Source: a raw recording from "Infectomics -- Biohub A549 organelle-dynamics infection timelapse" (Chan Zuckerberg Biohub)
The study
A collection of 3D timelapses of live A549 human lung adenocarcinoma cells carrying fluorescent reporters, uninfected or infected with a flavivirus, pairing light-sheet fluorescence with label-free imaging to follow organelles during infection. With this marker there are 16 Zika fields (well B2) and 4 uninfected fields (well A2).

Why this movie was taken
It is one field of the Zika condition (MOI 5), not chosen for what it shows. Left: fluorescence, green = SEC61B (endoplasmic reticulum), magenta = pAL17 (viral infection reporter). The archive labels the wells G3BP1; SEC61B is inferred from the plate name and signal pattern. From general knowledge, not the record, such sensors are anchored in the ER and move into the nucleus once cut by the viral protease. Right: label-free phase, same field, one plane. 67 frames, 30 min apart, 3 to 36 h after infection (taking the archive's 'hours post perturbation' as the first frame); 0.227 µm per pixel. Fluorescence is a projection that may not span the full cell depth; contrast is fixed, gamma 0.7, and bright parts can saturate. Bleaching, drift and focus are uncorrected. Fields of one well may overlap.

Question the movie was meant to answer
Do the infection reporter, the ER and cell shape change over this period, and if so when, how and in which cells?

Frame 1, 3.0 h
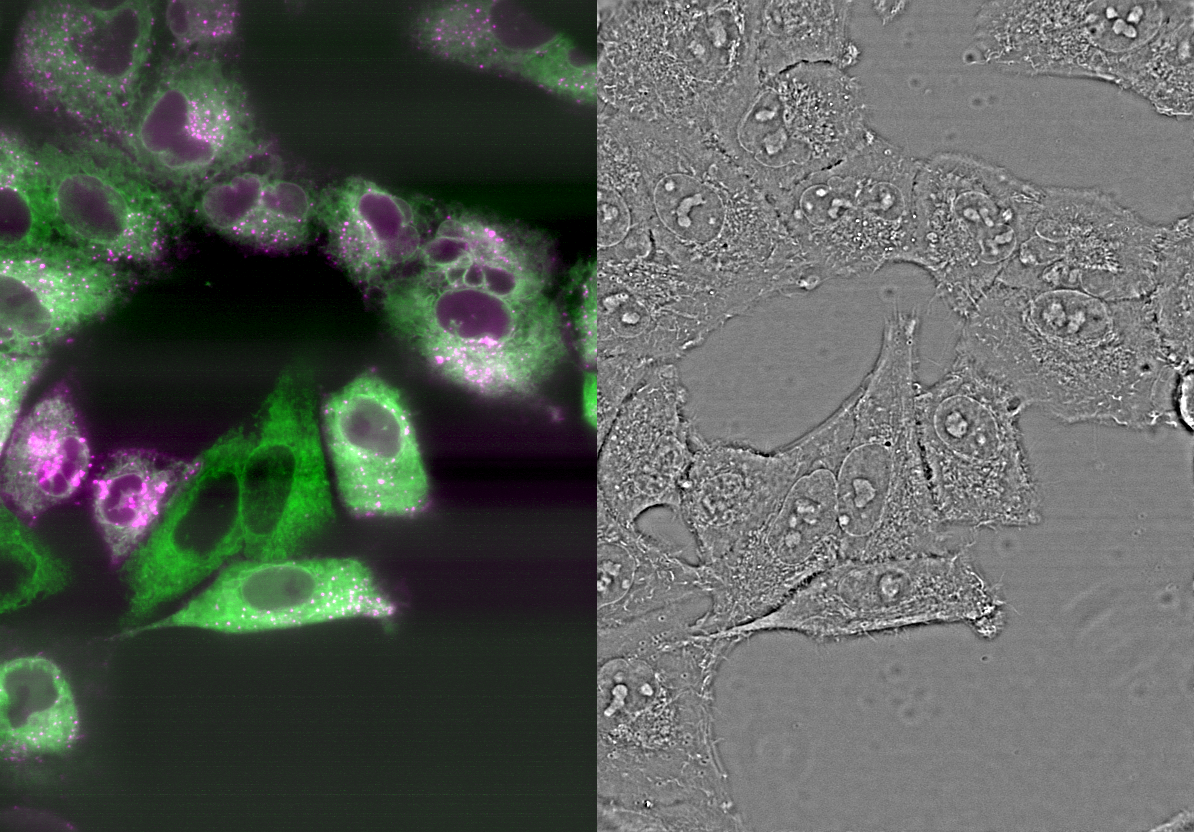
These are A549 lung epithelial cells, spread in a loose sheet with open gaps. Their ER, marked by SEC61B, runs from the nuclear envelope out to the periphery as the membrane network where secretory and membrane proteins are made. Flaviviruses translate their polyprotein at this membrane, and in other work they remodel it into replication compartments; in Zika-infected HeLa cells, scattered ER clusters grow, merge and converge beside the nucleus (PMC10754076). The pAL17 reporter is probably tethered to the ER until the viral NS2B-NS3 protease cuts it and frees a fragment to enter the nucleus. The movie therefore asks whether nuclear reporter, ER reorganisation and shape change appear, and in what order.

At 3 h the cells look healthy: they are flat and attached, with smooth nuclear outlines in most and prominent nucleoli in phase. The ER is reticular and spread through the cytoplasm, with no obvious perinuclear mass. Reporter sits mainly in cytoplasmic puncta and ER-like haze, with coarse clumps around the lobed nuclei of two small cells, possibly from overexpression or lysosomal accumulation. Many nuclei carry a faint reporter signal. Uninfected cells of a companion well show the same at this age, so it is a baseline and only a later rise would suggest cleavage. The central pair of nuclei lies in ER-bright cytoplasm with almost no reporter, so infection there could go unreported. One upper cell already has a fragmented, multilobed nucleus, and lobed or multiple nuclei also occur in the uninfected well, so that shape alone is not evidence of infection.

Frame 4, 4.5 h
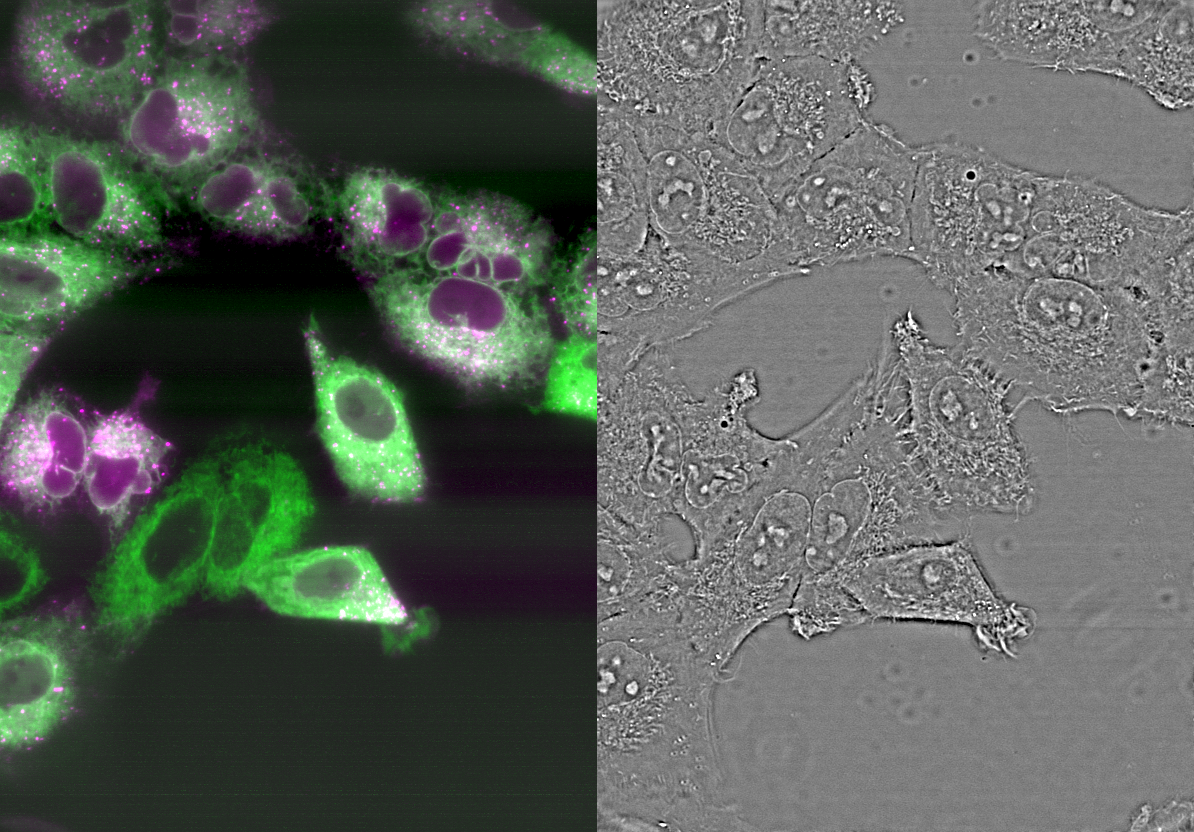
Migration dominates this interval. The tailed ER-bright cell below the central pair released its long trailing tail between 3.0 and 3.5 h, then pushed out a ruffled lamella at its opposite end by 4.5 h. The ER of the central pair withdrew from its pointed extension, while the neighbouring ER-bright cell grew a narrow process beside it. This fits ordinary actin-driven protrusion and adhesion turnover, and the ER simply follows each cell's shape; it remains reticular, with no clear perinuclear mass.

In the two small reporter-rich cells, the coarse clumps around the nuclei gave way to a finer juxtanuclear cloud, which leaves their lobed nuclei more cleanly visible with an even reporter signal. That signal is about the same at 3.0 and 4.5 h, so the change is in the cytoplasmic clumps rather than in nuclear entry. Elsewhere nuclei go both ways: the cell below the fragmented one is slightly brighter, the double-lobed nucleus and the one beside the fragmented cell are no brighter. Nothing here calls for viral cleavage, which would be early for much protease; focus and recovery of cell spreading can explain such small differences.

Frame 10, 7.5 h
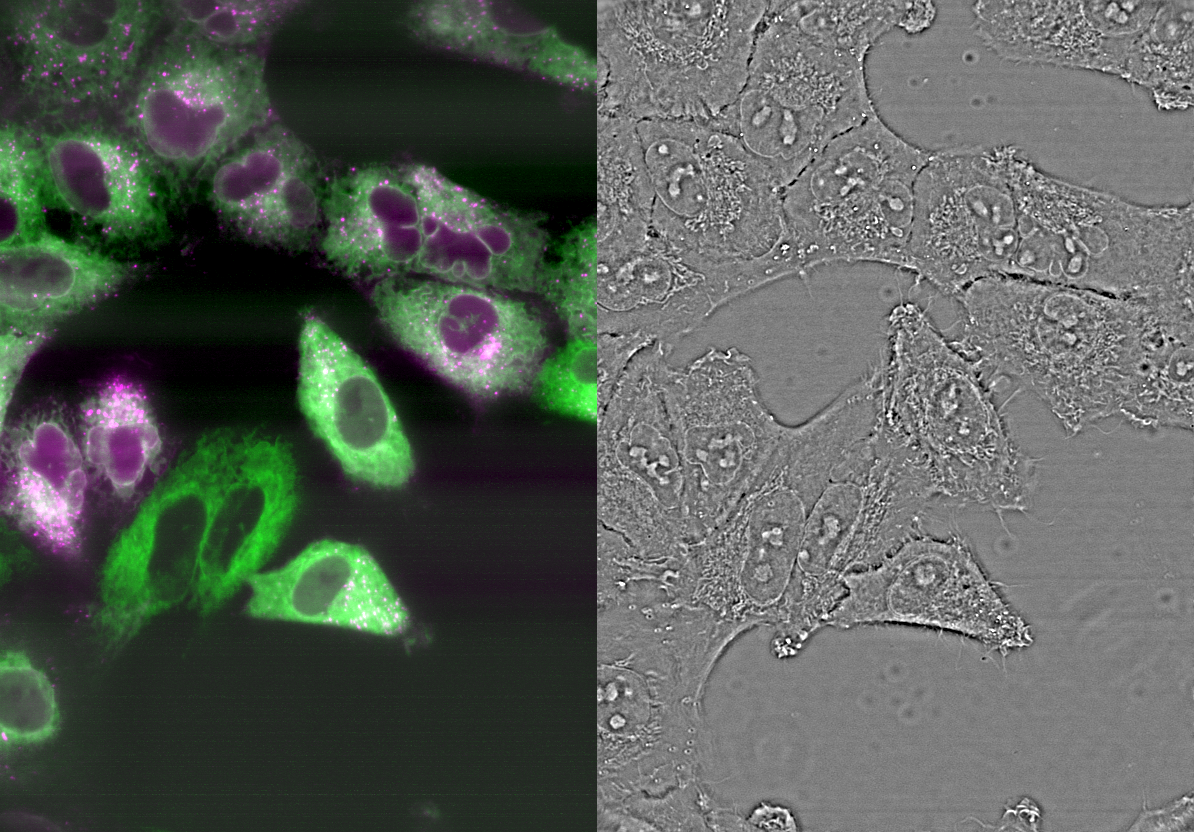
The cells mostly keep migrating and repositioning their organelles; the infection readout has not clearly advanced. In the two reporter-rich cells the granular reporter cloud polarises: one cell has gathered it on its gap-facing side by 5.0 h, while in its neighbour it swings round the nucleus to the opposite side by 7.5 h. Meanwhile a small ruffled projection at the gap edge gives way to a broad, flat lamella. The granules are probably lysosomal, Golgi or other secretory membranes gathered around a repositioning centrosome, so this asymmetry need not be viral.

Nuclear reporter in these cells fluctuates around its 3 h level without a sustained rise. The cell below the fragmented one pulls partly away from it, opening a cleft at their contact, and its nucleus becomes deeply indented beside a reporter cluster. In the triangular ER-bright cell, the bright patch at the leading tip disperses as ruffling subsides. The central pair's ER stays reticular, without a new perinuclear mass.

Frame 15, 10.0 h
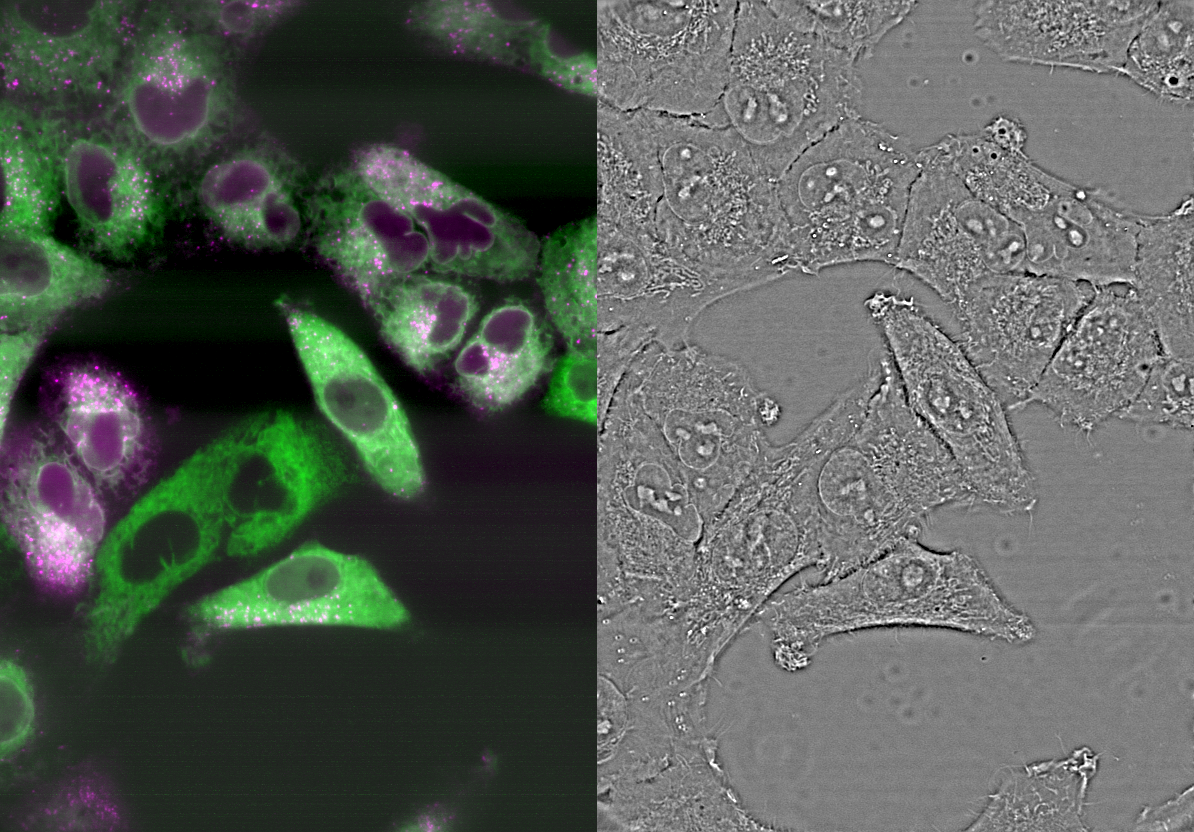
The cell below the fragmented one divides, so it is healthy enough at this stage to complete mitosis. It loses its nuclear reporter compartment and rounds up on retraction fibres by 8.5 h, with ER ringing the chromosome area at 9.0 h. Two daughters appear at 9.5 h and are flattening by 10.0 h. The cleft and indented nucleus I noted at 7.5 h were therefore probably preparation for division.

Both daughters regain nuclear reporter within about an hour, in lobed nuclei beside bright puncta. Their envelopes have probably resealed and are importing an already soluble pool, so this signal need not mean new cleavage. Elsewhere nuclear reporter shows no clear sustained rise.

In the central pair, the nuclei move apart and the ER thickens into a dense mass that indents or overlaps the gap-side nucleus from 9.5 h. This could be early viral remodelling, but crowding during migration fits equally well, and these cells carry almost no reporter. It needs to persist.

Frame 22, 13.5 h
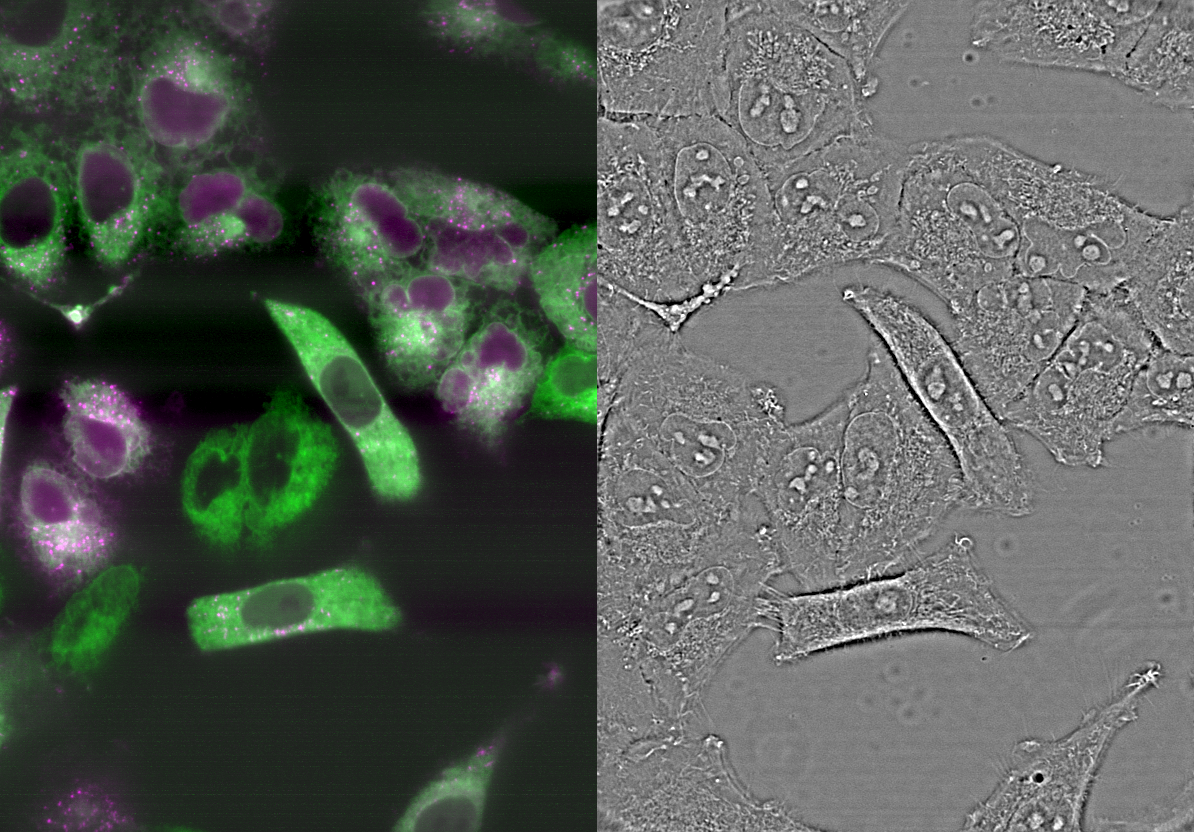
The left cell of the central pair divides, so the "pair" now consists of one daughter beside the original right-hand cell. By 10.5 h its ER has folded around the nuclear area, and at 11.0 h it rings a cleared area inside a contracted, phase-dark-edged body, probably mitotic. By 12.0 h there are two smaller ER-bright cells, the other daughter lying near the reporter-rich cells; both flatten quickly. The dense ER mass I flagged at 10.0 h did not persist: the right cell's ER contracts as its neighbour divides, then spreads again as a reticulum. Crowding and preparation for division now explain it better than viral remodelling.

Firmer candidates lie in the upper sheet. In the double-lobed cell a compact ER patch sits against the nucleus from 12.0 h through 13.5 h, and the cell with a rod-like nucleus beside the fragmented one gathers a similar patch from about 13 h. Both nuclei are still close to their baseline reporter level, so the ER gathers before any clear sign of cleavage. These could be early replication membranes or simply pericentrosomal ER. In the reporter-rich cells bright puncta thin out while the nuclei themselves dim to about three quarters of their 3 h level, so turnover, bleaching or focus fits better than cleavage.

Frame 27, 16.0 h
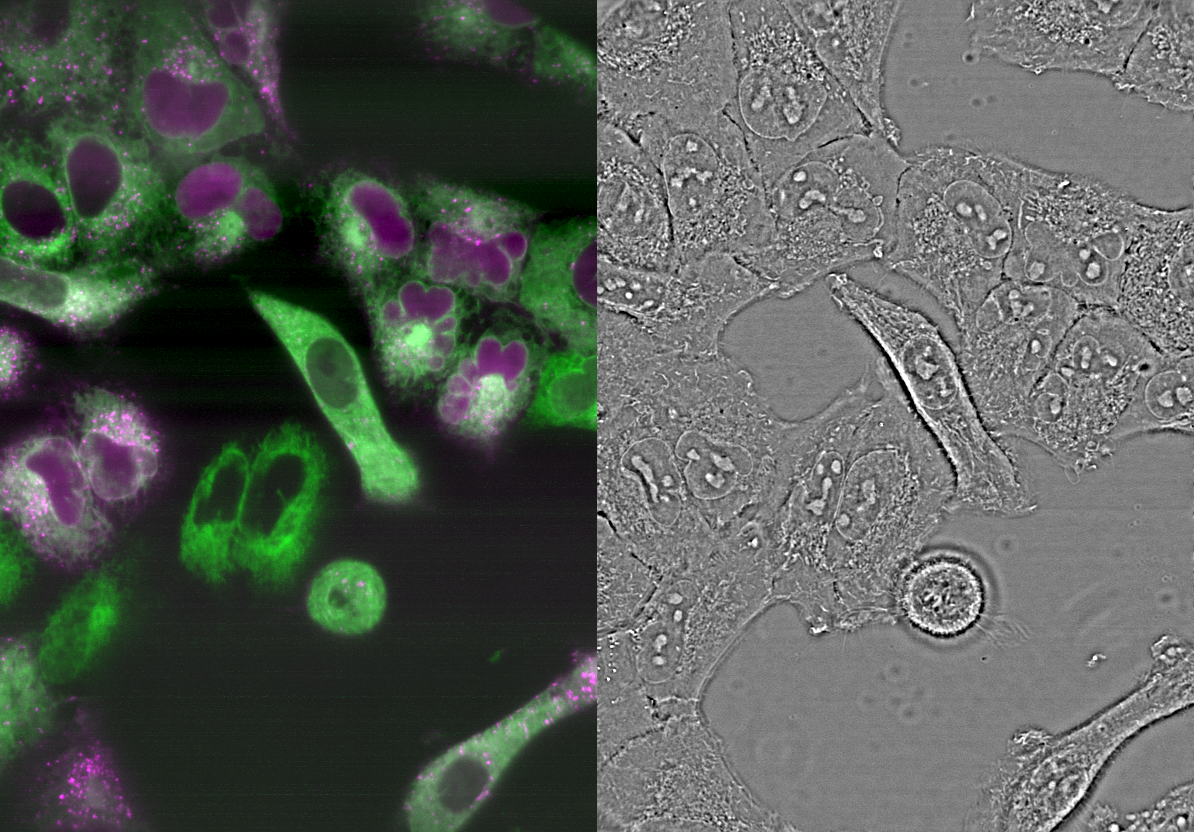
The firmest candidate for viral remodelling now lies in the two daughters of the upper-sheet division. Their SEC61B-labelled ER condenses into a compact juxtanuclear focus from about 14-14.5 h, and by 16.0 h the nuclear lobes are arranged around it like petals. In other flavivirus infections, replication membranes concentrate beside the nucleus (PMC10754076). A pericentrosomal ER mass pulling on nuclei already lobed since division remains possible. Nuclear reporter has begun to rise, but not in step with the ER: it has nearly doubled since 10-12 h in the lower daughter and in the double-lobed cell, whose ER patch persists, and is starting up in the rod-like nucleus, whereas the other daughter has an equally compact focus and no rise yet. Freed sensor may simply take longer to become detectable than the ER takes to gather.

The remodelling is not uniform: the central ER-bright pair keeps a reticular ER and smooth nuclei, with almost no reporter. The bar-shaped cell below them retracts to a triangle, then rounds abruptly by 15.5 h. At 16.0 h its ER surrounds a small cleared centre and retraction fibres remain, so it is probably entering mitosis, although early death is not excluded.

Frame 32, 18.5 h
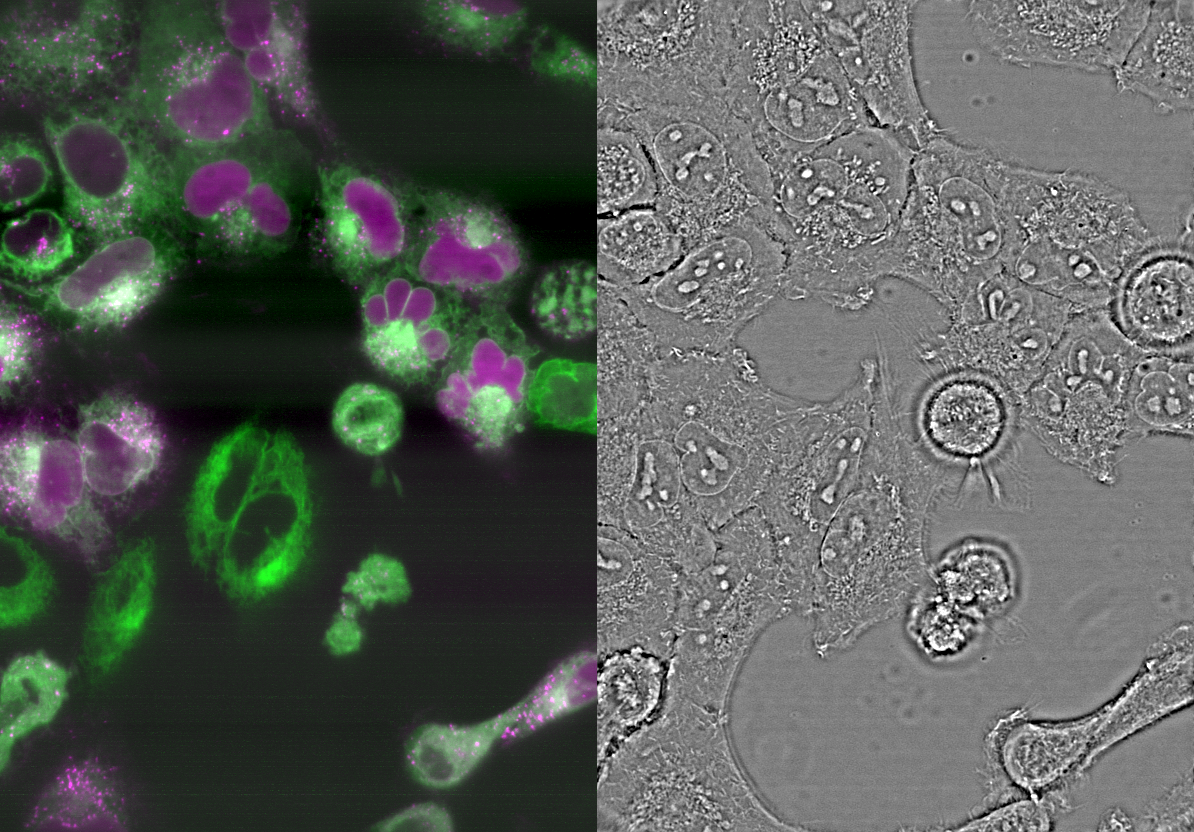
The upper-sheet cells strengthen their case as infected. In the two daughters, the juxtanuclear ER focus has persisted and enlarged, and by 18.5 h it presses the nuclear lobes into sharply separated petals; the second daughter's nuclear reporter now rises too, from about 17 h, some 2 h after its ER focus formed. The rod-like nucleus keeps its compact ER patch and has brightened more than twofold since 13 h, and the fragmented cell gathers its own patch beside a reporter-bright nucleus. This pairing fits replication-membrane accumulation with protease cleavage, though nuclear lobing predates it in some cells. In the double-lobed cell the patch loosens from 17 h while the nucleus stays bright, so a lasting focus is not required. The central pair keeps reticular ER and almost no reporter.

Elsewhere, cells still enter mitosis. The spindle-shaped ER-bright cell right of the central pair loses its clear nuclear outline at 17.0 h and is round on retraction fibres by 17.5 h. The lower spread cell rounds and appears as two by 18.0 h, and an upper-left cell also probably divides.

The formerly bar-shaped cell shows a plate-like band in phase, supporting mitosis, but after about 3 h rounded it abruptly becomes two unequal, blebbing masses. This could be turbulent cytokinesis or death from mitosis; respreading would distinguish them. A rounded cell at the right edge has clumped, patchy ER, possibly mitotic or stressed.

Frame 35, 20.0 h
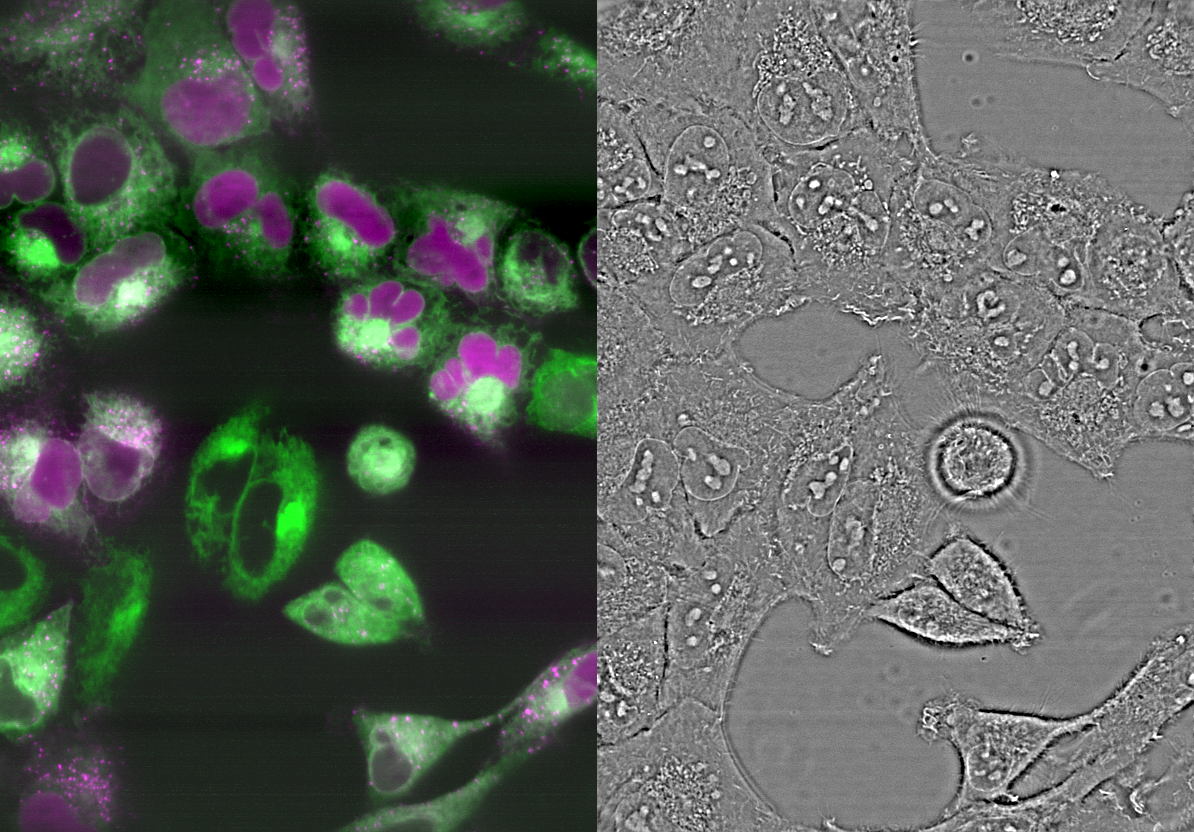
ER remodelling now reaches cells that carry almost no reporter. In the right cell of the central pair, a diffuse ER-bright patch tightens into a compact mass by 19.0-19.5 h, which then sits against the flank of a narrowing nucleus; its partner forms a smaller one. Unlike the 10.0 h mass, this focus sharpens over successive frames without an approaching division. It may mark replication membrane, so these cells' lack of nuclear reporter cannot exclude infection. The two small cells from the upper-left division also gather dense ER that indents their nuclei, but they have only just left mitosis, so ordinary reassembly of the ER is an equally good reading. Reporter keeps rising in the upper-sheet nuclei facing persistent ER foci, most in the lower daughter.

The blebbing masses from the bar-shaped cell smooth by 19.0 h and respread, so turbulent cytokinesis, not death, explains them. One daughter shows two nuclear-like clearings, perhaps from missegregation. The right-edge cell also reflattens, with a second nucleus appearing beside it at the field edge, so it has probably divided. The rounded spindle cell keeps a plate-like band through 19.5 h, a slow mitosis whose outcome remains open at 20.0 h.

